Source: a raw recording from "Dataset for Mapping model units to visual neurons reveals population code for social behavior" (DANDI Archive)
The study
The authors relate units of a deep neural network to lobula columnar (LC) visual neurons of male Drosophila, asking how LC types encode the sight of a female and guide courtship. They silenced LC types in courting males and, separately, imaged calcium in five types (LC6, LC11, LC12, LC15, LC17).

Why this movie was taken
It is one of many recordings made to measure LC responses to visual stimuli. A head-fixed male (4-7 days old) on an air-supported ball faced a screen on its right showing moving spots and an animated female varying in size, position and rotation. Imaged is one right-hemisphere optic glomerulus, the massed axon terminals of one LC type (not named in the file). Single-plane two-photon imaging; GCaMP6f brightens with calcium. Left: fluorescence, fixed contrast. Right: smoothed rise above each pixel's 25th percentile in the clip, black to white. 200 frames, 0-59.7 s, about 0.3 s apart, each averaging 15 raw frames; an excerpt from a longer session, not chosen for its content. Stimulus times and scale are unrecorded. Sideways motion was corrected; depth motion and bleaching were not. Fine speckle is photon noise.

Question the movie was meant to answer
Does calcium in this glomerulus change during the visual session, and if so when, where and how strongly?

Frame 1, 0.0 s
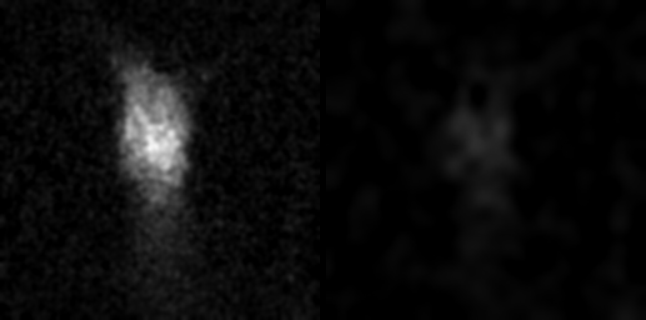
The axon terminals of one LC type are close to resting calcium as the clip opens. Each LC neuron spreads its dendrites over a small patch of the lobula, where it reads a local part of the visual scene. It then sends an axon into the central brain, where all axons of that type bundle into one optic glomerulus. From other work, much of the retinal map is lost there, so the glomerulus reports mainly what feature was seen, and how strongly, to downstream neurons that guide behaviour such as courtship. Spikes or graded depolarisation arriving at the terminals should open voltage-gated calcium channels, driving transmitter release and brightening GCaMP6f. The experiment asks whether moving spots and a fictive female recruit this population.

The packed terminals form a compact, elongated, mottled mass, brightest in its core, with a dimmer extension at one end that may be axons or out-of-focus neuropil. That resting glow reflects indicator amount and terminal density as well as calcium, so it does not show activity by itself. The rise map is nearly black: the core sits only faintly above its own low baseline, and one small spot shows no rise at all. This could be weak residual calcium, less bleaching early on, or noise.

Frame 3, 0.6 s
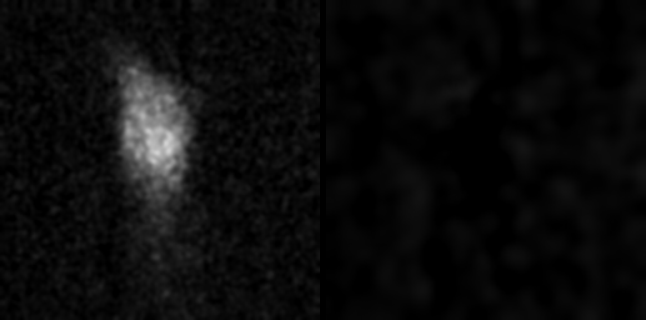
The terminals stay close to resting calcium, with no sign of a visual response yet. The faint rise over the glomerulus at the start shrinks to a few patches by 0.3 s. By 0.6 s it is gone from nearly the whole terminal mass, and the core has dimmed by about an eighth, to or below its own baseline.

The tail of a small earlier calcium signal could fall this way: pumps and buffers clear calcium from the terminals, and GCaMP6f then releases its own calcium over a few hundred milliseconds. A slight shift of the brain in depth is at least as likely, because the dim upper tip brightens a little as the core fades, which clearance in a shared population would not do. Gradual bleaching, which I raised earlier, is a poor explanation for so quick a drop. The remaining glow probably reflects indicator density and resting calcium, giving a low reference for any later response.

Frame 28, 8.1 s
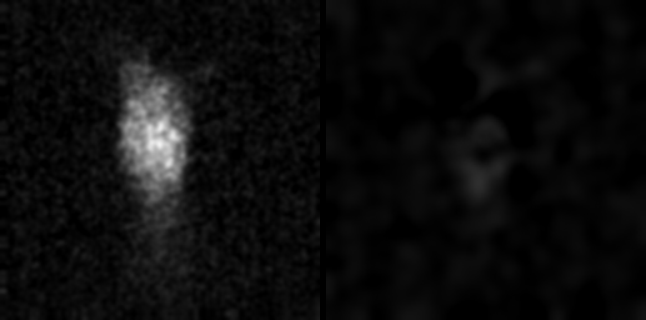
The LC terminals stay near resting calcium for most of this interval, so whatever the male saw did not measurably drive this population. Faint patches come and go in different places. They are somewhat stronger than those in surrounding tissue, as photon noise should be where indicator is dense.

At 3.9 s and again at 5.1-5.4 s nearly the whole core falls about a tenth below its usual glow, while the upper tip brightens slightly. Inhibition could lower calcium in the core, but opposite changes in tip and core fit better with a brief shift of the brain in depth that swaps the terminals in the plane.

At 8.1 s the pattern reverses: the upper tip fades to about three quarters of its usual glow, the flank narrows, a faint strand appears beside the upper end, and the lower core rises weakly. A few axons beginning to fire could do this, but a displacement the other way is at least as likely. A calcium response should grow or decay over the next frames while the outline stays constant.

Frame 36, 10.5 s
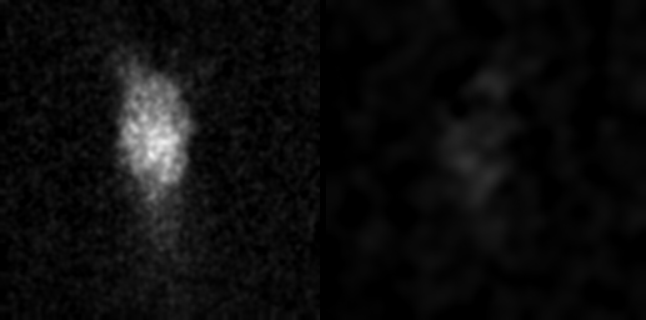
The LC terminals remain near resting calcium, and the weak rise in the lower core at 8.1 s did not become a response. GCaMP6f signal from a firing population should build or decay smoothly in the same terminals over several frames. Instead, the faint patches rearrange within the glomerulus every 0.3-0.6 s and weaken at 9.6 s. At 10.5 s they cover somewhat more of the terminal mass, but no more strongly than at 8.1 s, and the core as a whole stays only a few percent above its usual glow.

Photon noise explains much of this: it is larger where indicator is dense, and even resting terminals spend most of their time slightly above a 25th-percentile baseline. The upper tip meanwhile stays about a tenth dimmer than usual from 8.1 s on, so the brain probably remains slightly displaced in depth, opposite to the shifts at 3.9-5.4 s, which could also lift the core slightly. Sparse firing in a few axons remains possible. So far, nothing shows that a visual stimulus recruited this LC type.

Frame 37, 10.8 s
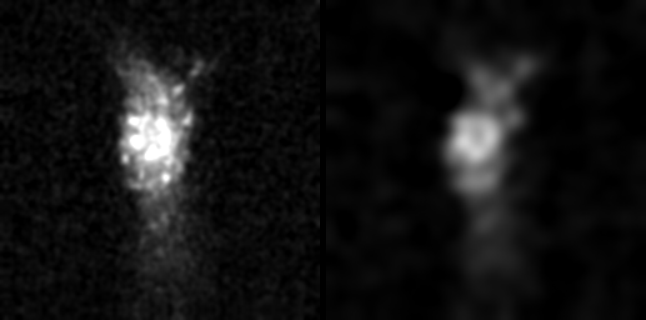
The LC terminals now fire together: calcium jumps across much of the glomerulus within a single 0.3 s step, the first convincing response in the clip. In absolute terms the core rises far above anything seen before, and the lower rim, the side strand and the dim lower extension rise less. Resting mottle gives way to bright puncta, probably boutons where calcium channels open as spikes or depolarisation arrive. So sudden an onset fits GCaMP6f's fast rise and many LC neurons being driven at once, probably by a moving spot or the fictive female, though stimulus timing is unknown.

The strongest rise sits where indicator is densest, so the core need not be the most active part. Relative to its own resting glow the core gains about half, the lower extension at least as much, and the side strand roughly doubles. The upper flank loses a little signal and the outline narrows, so the brain probably also moved, bringing different terminals into the plane. Movement alone is a weaker explanation, because earlier outline shifts barely brightened the core. A decay over the next second or so would support calcium.

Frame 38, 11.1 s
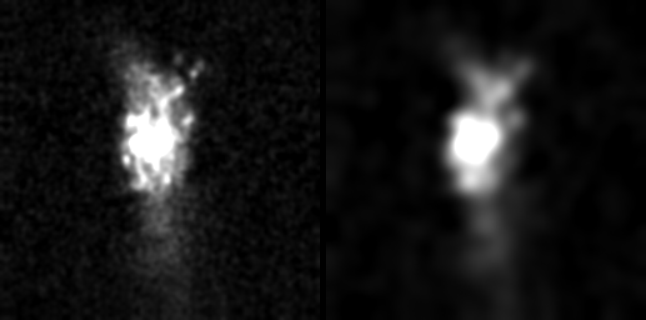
Calcium keeps climbing in the LC terminals, so their drive has lasted beyond the first 0.3 s and entry still outpaces clearance. The core now reaches the top of both display ranges, hiding its true peak and any differences between its boutons. The lower rim almost catches up, and the terminals toward the upper end nearly double their rise. The side strand and the dim lower extension each gain about another third.

The glomerulus largely keeps its outline while it brightens, which favours calcium over the brain movement I considered at 10.8 s. The broader rise could mean that more LC neurons joined as an object crossed or grew in their receptive fields, or that the same axons fired for longer. GCaMP6f's own rise time and the averaging within each frame could also stretch a brief burst over two frames. The strand's separate bright boutons are probably active axons, whereas spread into the diffuse lower extension may be active axons or out-of-focus glow from the core. Decay has yet to be seen.

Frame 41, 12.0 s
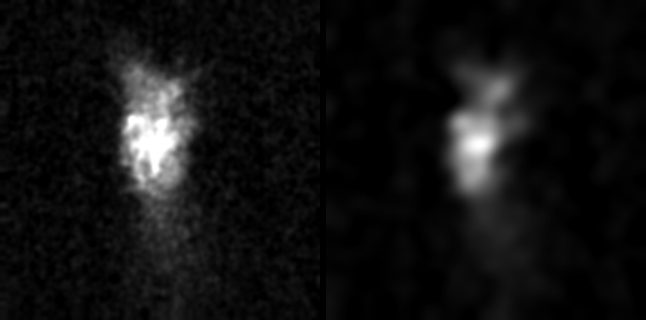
The LC terminals now clear their calcium, giving the decay I was waiting for and making this a transient response rather than a lasting shift of plane. The core stays at the top of the rise map through 11.4 s, the saturated area shrinks by 11.7 s, and by 12.0 s only a small central patch remains bright while the surrounding terminals and lower rim have dropped sharply. The upper terminals, which never saturated, already weaken by 11.7 s, so the core may have begun falling behind its clipped signal.

Drive to the population probably faded around 11.4-11.7 s, perhaps as an object left the receptive fields or stopped, or as the neurons adapted. Pumps and buffers would then outpace calcium entry, with GCaMP6f's own unbinding slowing the visible fall. The glomerulus broadly keeps its outline, although the side strand's bright boutons fade into blur, where slight movement could contribute. Calcium is still well above rest.

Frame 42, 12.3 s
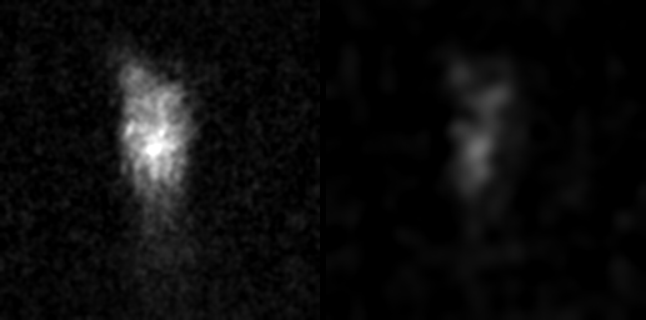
The LC terminals lose more than half of their remaining calcium signal in this single 0.3 s step, so drive to the population has probably largely stopped. The core falls from the top of the rise map to a moderate grey, and the lower rim and the shoulder beside the core dim with it. The upper terminals, already weaker, fall by about half. A near-simultaneous decline across the glomerulus suggests that the axons lost a shared input, leaving pumps and buffers to clear calcium. So steep a fall is about as quick as GCaMP6f can report, which leaves little room for continued strong firing.

Movement probably adds to the drop: the upper tip becomes more distinct and gains a faint rise while the rest dims, and the side strand is no longer distinct. That tip is therefore weak evidence for newly active axons. The core remains above rest, so recovery is incomplete.

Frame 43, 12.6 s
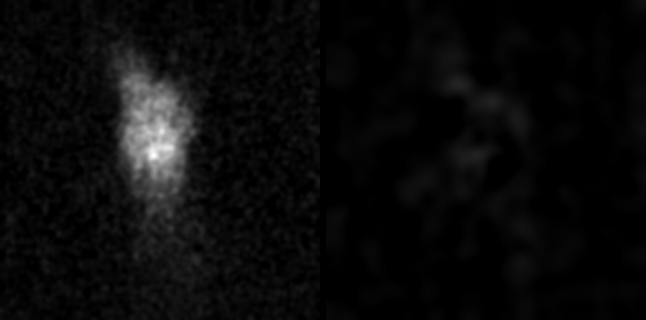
The LC terminals have cleared nearly all of their evoked calcium, closing a transient that lasted about 1.8 s from its onset at 10.8 s. The core and lower rim, still moderately raised at 12.3 s, fall to faint patches like those of the resting period, and the core's raw glow returns to its resting mottle. With drive gone, pumps and buffers can restore low calcium within about a second of the saturated peak, so transmitter release has probably fallen back too and the population is ready to signal another object.

The last step is steep even for GCaMP6f, so movement may have helped: the upper tip reaches further out, and the residual patches no longer match the responding core. That tip gains no stronger rise, which weakens the case for newly active axons there. Because the map cannot show values below baseline, a brief undershoot would be hidden.

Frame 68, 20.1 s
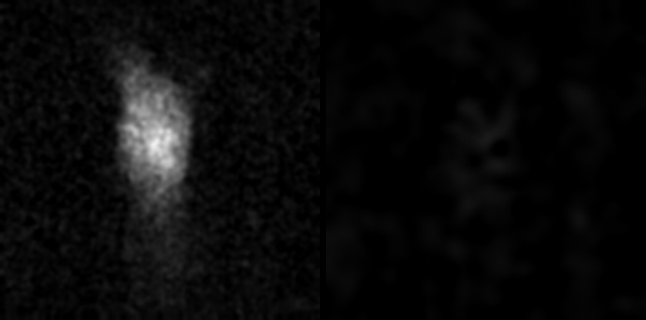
The LC terminals stay at resting calcium after their response, with no second burst or lasting elevation seen by 20.1 s. At 12.9 s the core drops about a sixth below its usual glow while the upper tip brightens by about a quarter and the outline tapers. Calcium could undershoot after strong firing, but it should not brighten the tip, so the brain probably shifted in depth just as the transient ended. That shift may have steepened the last part of the fall.

The core regains its resting glow by 13.8 s with the glomerulus's usual outline. The evoked calcium has therefore been cleared, and a lasting shift of plane cannot explain the 10.8-12.6 s event. A smaller dip in the core follows at 15.0-15.3 s.

Faint rises gather over the core at 18.9 and 20.1 s, but they change shape, leave gaps within it and are no stronger than the earlier resting flicker. Photon noise probably explains them, though sparse firing remains possible.

The quiet could mean that no effective object was on the screen, or that one was shown but the neurons were adapted or suppressed. Without stimulus times, the movie cannot separate these.

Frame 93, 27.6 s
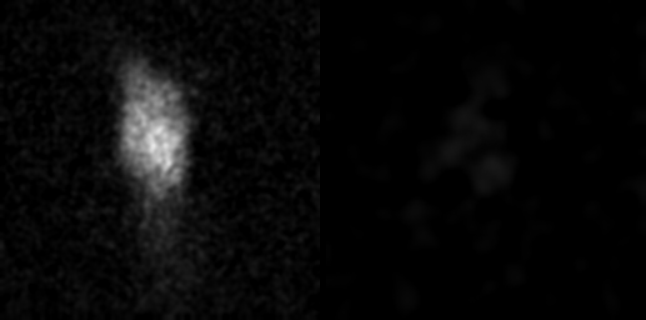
The LC terminals stay near resting calcium through this interval, apart from a small, local rise at 24.9-25.2 s that is probably real calcium. Until then only faint patches appear, in changing places, as in the earlier resting flicker, with a slightly stronger set in the core at 23.7 s. At 24.9 s a compact spot in the core brightens beyond that flicker, and it holds the same place at 25.2 s with matching bright spots in the raw glow. It is less than a third as strong as the 10.8-12.0 s response. Most of it has gone by 25.5 s, and only weak, rearranged patches remain at 27.6 s.

A few LC axons firing briefly could do this, because photon noise should not fill the same terminals in two successive frames, and the tip and outline stay much as they were. A slight depth shift could still contribute. No population-wide response recurs.

From 20.4 s the faint glow outside the glomerulus also falls to about a quarter of its earlier level and stays steady. Terminal calcium cannot explain that; less stray light from the stimulus screen is a likely guess. If so, a darker screen did not by itself recruit the population.

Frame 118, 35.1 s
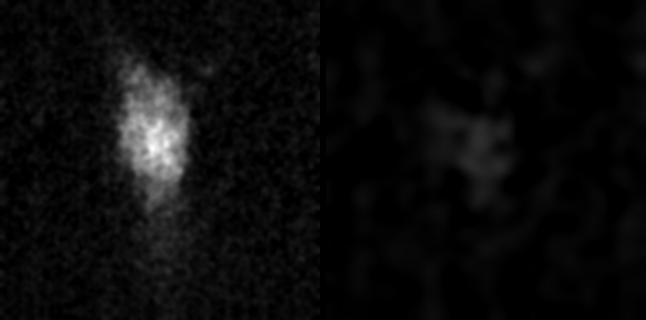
The LC terminals remain near resting calcium, with no population response by 35.1 s. At 28.8-29.4 s nearly the whole core falls 11-15% below its usual glow while the upper tip is faintly raised, so the brain has probably shifted in depth again, as at 12.9 s; by 29.7 s the core has recovered. Weak rises then return to the core, as separate bands at 32.7 s and a more connected patch by 34.8-35.1 s. The core as a whole sits about 4-7% above rest from 33.9 s, far below the 10.8-12.0 s response. Photon noise alters the patches' shapes but should average out across the core. Because the tip is dim over much of the same period, slow depth drift is a likely cause, although sparse drive to a few LC neurons remains possible.

At 29.1 s the faint haze outside the glomerulus returns, then flickers around its level before 20 s. Calcium in these terminals cannot explain that; stray light from the stimulus screen is the likeliest source, because in recordings from other flies this glow cuts out abruptly, sometimes just as the terminals respond. Here its return brought no population response, though one during the depth shift could have been missed.

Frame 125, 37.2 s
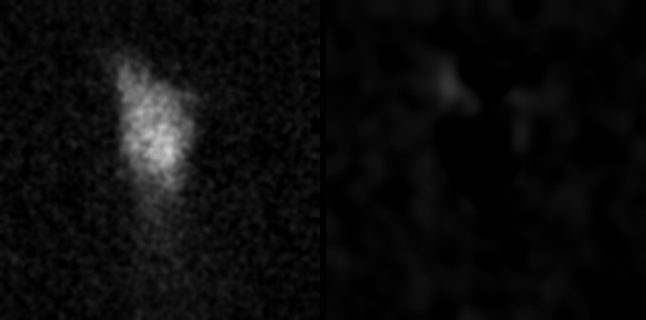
The LC terminals do not build on the weak core rise at 35.1 s: it roughly halves by 35.4 s, lingers at 3-5% above rest until 36.3 s, and has gone by 36.6-36.9 s, with only faint, rearranging patches. So slow and shallow a change fits drift in depth or very sparse firing, not a response. The haze around the glomerulus is also brighter from 35.4 s and could account for a small part of it. The spot beside the upper end is lost at 35.4 s, which favours movement.

At 37.2 s the core drops to or below its baseline as one block, about a tenth under its usual glow, and loses its bright puncta. Inhibition could lower resting calcium, but it should not reshape the glomerulus. Here the upper tip and one flank gain a faint rise while the core dims, and the outline becomes more tapered, as at 12.9 s. The brain has therefore probably shifted, likely in depth, swapping which terminals lie in the plane. The tip's rise is weak evidence for active axons, and no population response is seen.

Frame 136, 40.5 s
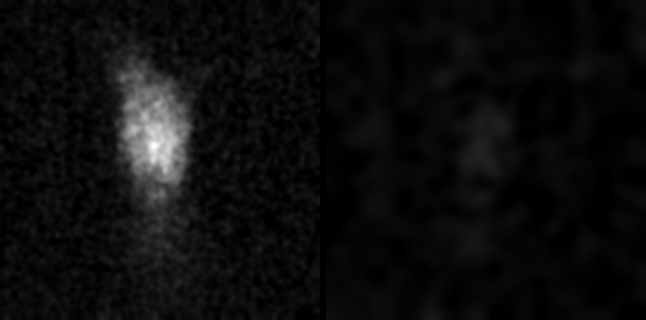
The LC terminals remain near resting calcium, with no population response. The displacement of 37.2 s deepens before it reverses: at 38.1 s the core is about a fifth below its usual glow and the upper tip nearly a third above, a rise stronger than the resting flicker. Most of the core's loss is made up within the next 0.3 s, by 38.4 s, although it still lies slightly below its baseline. Small patches return to it at 39.0 s, and only a curved band along its flank is raised at 39.3 s. By 39.9 s the tip's rise is almost gone, and at 40.5 s the core has regained its bright centre.

This opposite change in tip and core supports a swap of terminals in the plane, as the brain moves and then returns toward its earlier depth, over release from inhibition, which need not dim the tip as the core recovers. The tip's rise, held for about 2 s, is therefore poor evidence for firing axons. The core's faint rise at 40.5 s is no stronger than earlier resting flicker; sparse LC firing could contribute, but only continued growth would show it.

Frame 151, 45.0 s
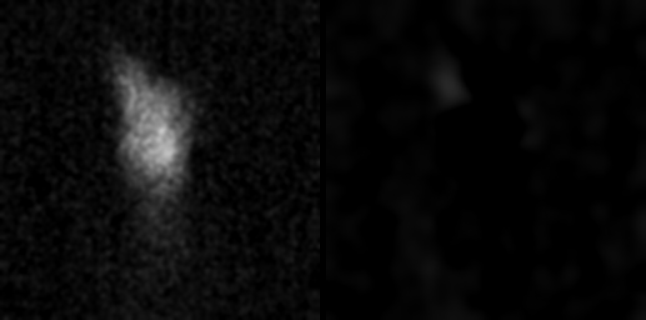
The LC terminals remain near resting calcium, and the weak core rise at 40.5 s does not grow into a response. It is nearly gone by 41.4 s. A slightly stronger patch through the core at 42.0 s has broken up by 42.6 s, and only scattered faint patches follow until 44.4 s. Brief, sparse LC firing could produce the 42.0 s patch, but photon noise in dense indicator explains it as well.

At 45.0 s the brain probably shifts in depth again, repeating the swap of 37.2 s. The core drops to or below baseline and loses its bright puncta, while the upper end tapers and its tip gains a compact rise. That this pairing of dim core, raised tip and changed outline recurs strengthens the case for movement over inhibition of the terminals. The tip's rise, though stronger than the resting flicker, is therefore poor evidence for newly active axons. While the plane is displaced, a weak core response could be missed.

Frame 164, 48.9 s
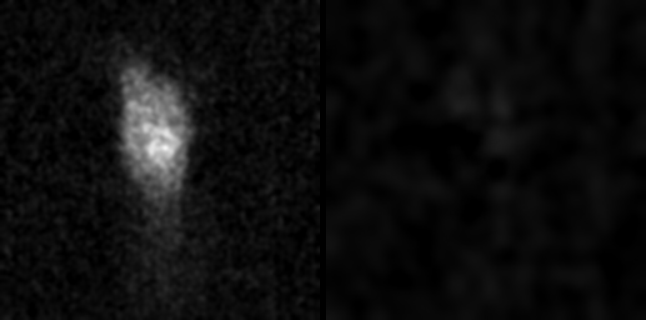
The LC terminals stay near resting calcium through 48.9 s, and the dim core of 45.0 s recovers as the brain probably drifts back toward its earlier depth. The core is still about an eighth below its usual glow at 45.3 s. By 45.6 s it regains its bright puncta while the tip's rise weakens, and by 46.2 s that rise is gone. The return is quicker than the recovery after 37.2 s, but tip and core again change in opposite directions with the outline, which fits a swap of terminals in the plane better than release from inhibition.

Only faint patches follow, in the core at first, then among the upper terminals at 47.7-48.3 s and in both places at 48.9 s. They keep changing shape and are no stronger than resting flicker, so photon noise explains them well, though sparse LC firing remains possible. At 48.3-48.9 s a faint haze also lifts the surrounding tissue, as it did from 29.1 s, and may slightly inflate these patches. The response at 10.8-12.6 s remains the only population-wide one.

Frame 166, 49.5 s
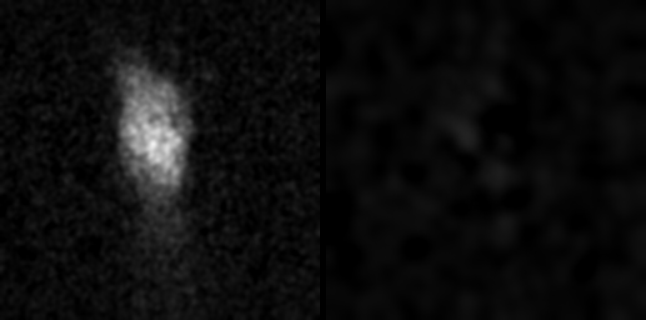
The LC terminals stay at resting calcium, with no visual response by 49.5 s. The faint rises among the upper terminals and core at 48.9 s do not persist: by 49.2 s they have rearranged into weak bands around the core. By 49.5 s they are a small patch along one flank and another in the lower core, while part of the opposite upper flank lies at or below its baseline.

GCaMP6f signal from a steadily driven group of axons should stay in the same terminals from one frame to the next. This reshuffling within 0.3 s, at no greater strength than the earlier flicker, fits photon noise in dense indicator better, although very sparse firing could hide beneath it. The core keeps its raw glow and the glomerulus nearly its whole outline, so the depth shift of 45.0 s has not recurred and a strong population response would probably have been seen.

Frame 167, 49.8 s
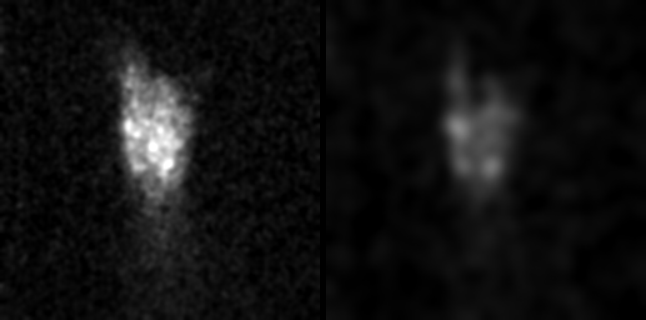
The LC terminals brighten together within one 0.3 s step, probably the start of a second population response. The terminal mass gains about a quarter of its resting glow, well above the resting flicker, and bright puncta, probably boutons, replace the mottle of 49.5 s. Many LC neurons were probably driven at once, perhaps by a spot or the fictive female, opening calcium channels at their terminals. The strongest rises sit in one flank and the lower core rather than the dense centre, so some axons may be driven harder than others. The core stays below its saturated level of 11.1 s, and the dim lower extension gains only slightly.

The upper tip lengthens and a notch separates it from the neighbouring shoulder, so the brain probably moved too, which could exaggerate the flank and tip. But at 37.2 and 45.0 s, with the tip raised by a similar amount, the core dimmed by a tenth or more, whereas here it gains about a fifth. That favours calcium, and a similar shift now could even hide part of the core's rise. Further growth or a smooth decay would support this.

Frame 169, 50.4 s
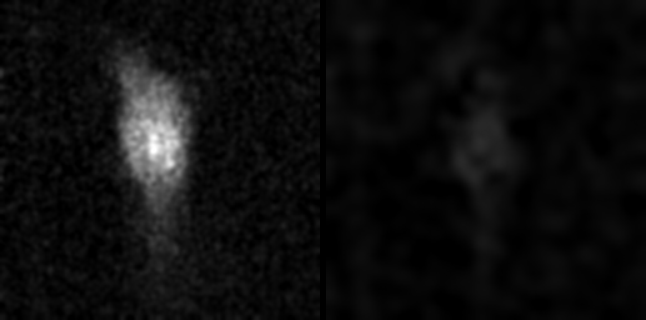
The LC terminals do not build on the rise at 49.8 s: across the terminal mass it falls from about 26% to 15% above rest at 50.1 s and to 7% at 50.4 s. That is close to halving every 0.3 s, about the pace of GCaMP6f after a short burst in other neurons (half-decay roughly 0.3 s; PMC5138832). If this was calcium, many LC neurons were driven only briefly, perhaps as an object crossed their receptive fields quickly or drove them weakly, and pumps then cleared the small load. At 50.1 s the signal fades in the same flank and lower-core terminals where it was strongest, as a decaying transient should and photon noise should not. At 50.4 s a weak residue is left in the core. The event is far weaker and shorter than the 1.8 s response at 10.8 s.

Movement cannot be excluded. The elongated tip and the notch beside it persist at 50.1 s and disappear by 50.4 s, as the glomerulus regains a smoother outline and a faintly raised lower extension. A brief, weak population response mixed with a depth shift is the likeliest reading, with its true size uncertain.

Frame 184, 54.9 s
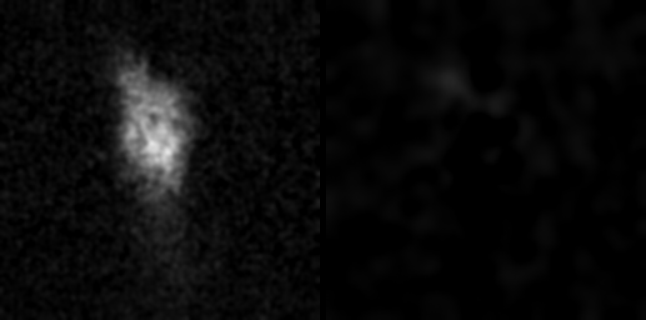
The LC terminals return fully to rest after the brief rise at 49.8 s, and no new population response follows by 54.9 s. The weak core signal left at 50.4 s has more than halved by 51.0 s, and by 51.9 s most of the core lies at or below its baseline, so pumps and buffers have probably cleared whatever calcium entered. Only faint patches among the upper terminals follow. At 54.0 s a compact, ring-like core patch appears, but it is no stronger than earlier resting flicker and is gone by 54.9 s, so photon noise or sparse LC firing could explain it.

At 54.9 s the tip gains a weak rise while the core dims slightly, by about 4%, so the brain has probably shifted in depth again, but much less than at 37.2 and 45.0 s. The sign is the same as in those shifts: the core falls when the tip rises. A notch like that of 49.8 s again sets off the tip, but the smaller displacement makes this frame only weak support for calcium at 49.8 s.

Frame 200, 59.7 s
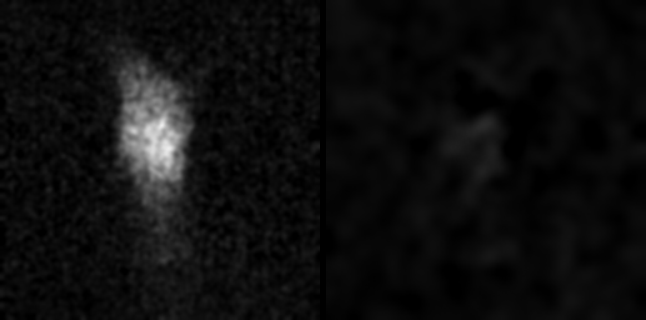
The LC terminals stay near resting calcium to the end of the clip, with no further population response. The tip's weak rise at 54.9 s is gone by 55.8 s as faint signal returns to the flank and core, so the brain has probably drifted back from its small depth shift. Weak patches then keep rearranging: around a dark gap in the core at 56.4 s, then on the upper flank at 57.3 s. The branched core patch at 59.7 s is more connected but still weak. Sparse LC firing could add to it, but photon noise suffices, and a faint haze over the surrounding tissue from 58.2 s may inflate it.

Over the minute, this glomerulus gave one strong response at 10.8-12.6 s, largest in absolute terms in its dense core, one brief, weaker, probable response at 49.8 s, partly confounded by movement, and one small local rise in the core at 24.9-25.2 s. Such rare recruitment would suit neurons tuned to particular objects or motions, but without stimulus times the movie cannot show what drove them, or whether other stimuli failed to.

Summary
LC neurons read local patches of the visual scene in the lobula and send their axons into one optic glomerulus, where pooled terminals signal to downstream neurons. When the terminals are driven, calcium enters through voltage-gated channels and GCaMP6f brightens; pumps and buffers then restore rest.

The terminals stayed near resting calcium until 10.5 s. At 10.8 s they fired together, and by 11.1 s the core exceeded the display range, while the upper terminals, side strand and lower extension rose less in absolute terms. The signal fell from about 11.7 s and was cleared by 12.6 s, so the population was driven only briefly. A small, local core rise followed at 24.9-25.2 s, probably a few axons. A weaker population rise of about a quarter at 49.8 s fell to 15% by 50.1 s, 7% by 50.4 s and about rest by 50.7 s; it was probably calcium mixed with brain movement. Otherwise the terminals stayed near rest to 59.7 s. Probable depth shifts, in which the core dimmed by up to a fifth as the upper tip rose, came at 3.9-5.4, 12.9, 28.8-29.4, 37.2-38.1 and 45.0-45.3 s, with a slight one at 54.9 s.

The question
Yes, calcium in this glomerulus changes during the session, and the movie shows this clearly for one event. From 10.8 to 12.3 s most of the terminal mass rises strongly, by more than half at its clipped peak; the quiet frames at 10.5 and 12.6 s bracket it. The 49.8-50.4 s frames show a second, weaker rise, strongest in one flank and the lower core, which is only probable. Strength is answered partly: the first peak is clipped, the map is not normalised to indicator density, and depth motion is uncorrected. Without stimulus times or the LC type, the movie cannot show that a spot or the fictive female caused either event.

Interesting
1. The first response looks core-centred mainly because the core glows most at rest. At 11.1 s the strand's signal at least doubles and the lower extension about doubles, against about 60% in the upper terminals and at least 70% in the clipped core. Some axons may be driven harder, but other work found little detectable retinotopy within most LC glomeruli (PMC5293491), and movement or out-of-focus light could contribute. I am confident of the pattern, unsure of its cause. Unclipped ΔF/F with spots at different positions would test it.

2. Both population rises begin with a change of outline (10.8 and 49.8 s), and a depth shift follows the first at 12.9 s. The male may have moved as he responded. Walking is unlikely to have caused the rises by raising gain: in other flies it lowers small-object responses in the LC11, LC12 and LC15 glomeruli and not significantly in LC6 or LC17 (PMC9651947). Confidence is low: only two events, and the other shifts dimmed the core. Ball tracking and a calcium-independent red marker could separate these.

3. The haze around the glomerulus may report the screen. It drops to about a quarter at 20.4-28.8 s; in other flies of this dataset it blanks for about 2 s, and in one of them calcium rises at each of three drops. Here neither population rise begins with such a step, and the long dim period brought only the small local rise, so overall darkening alone did not drive this population. Confidence is moderate that this is screen light, low on what was shown. Stimulus logs would settle it.

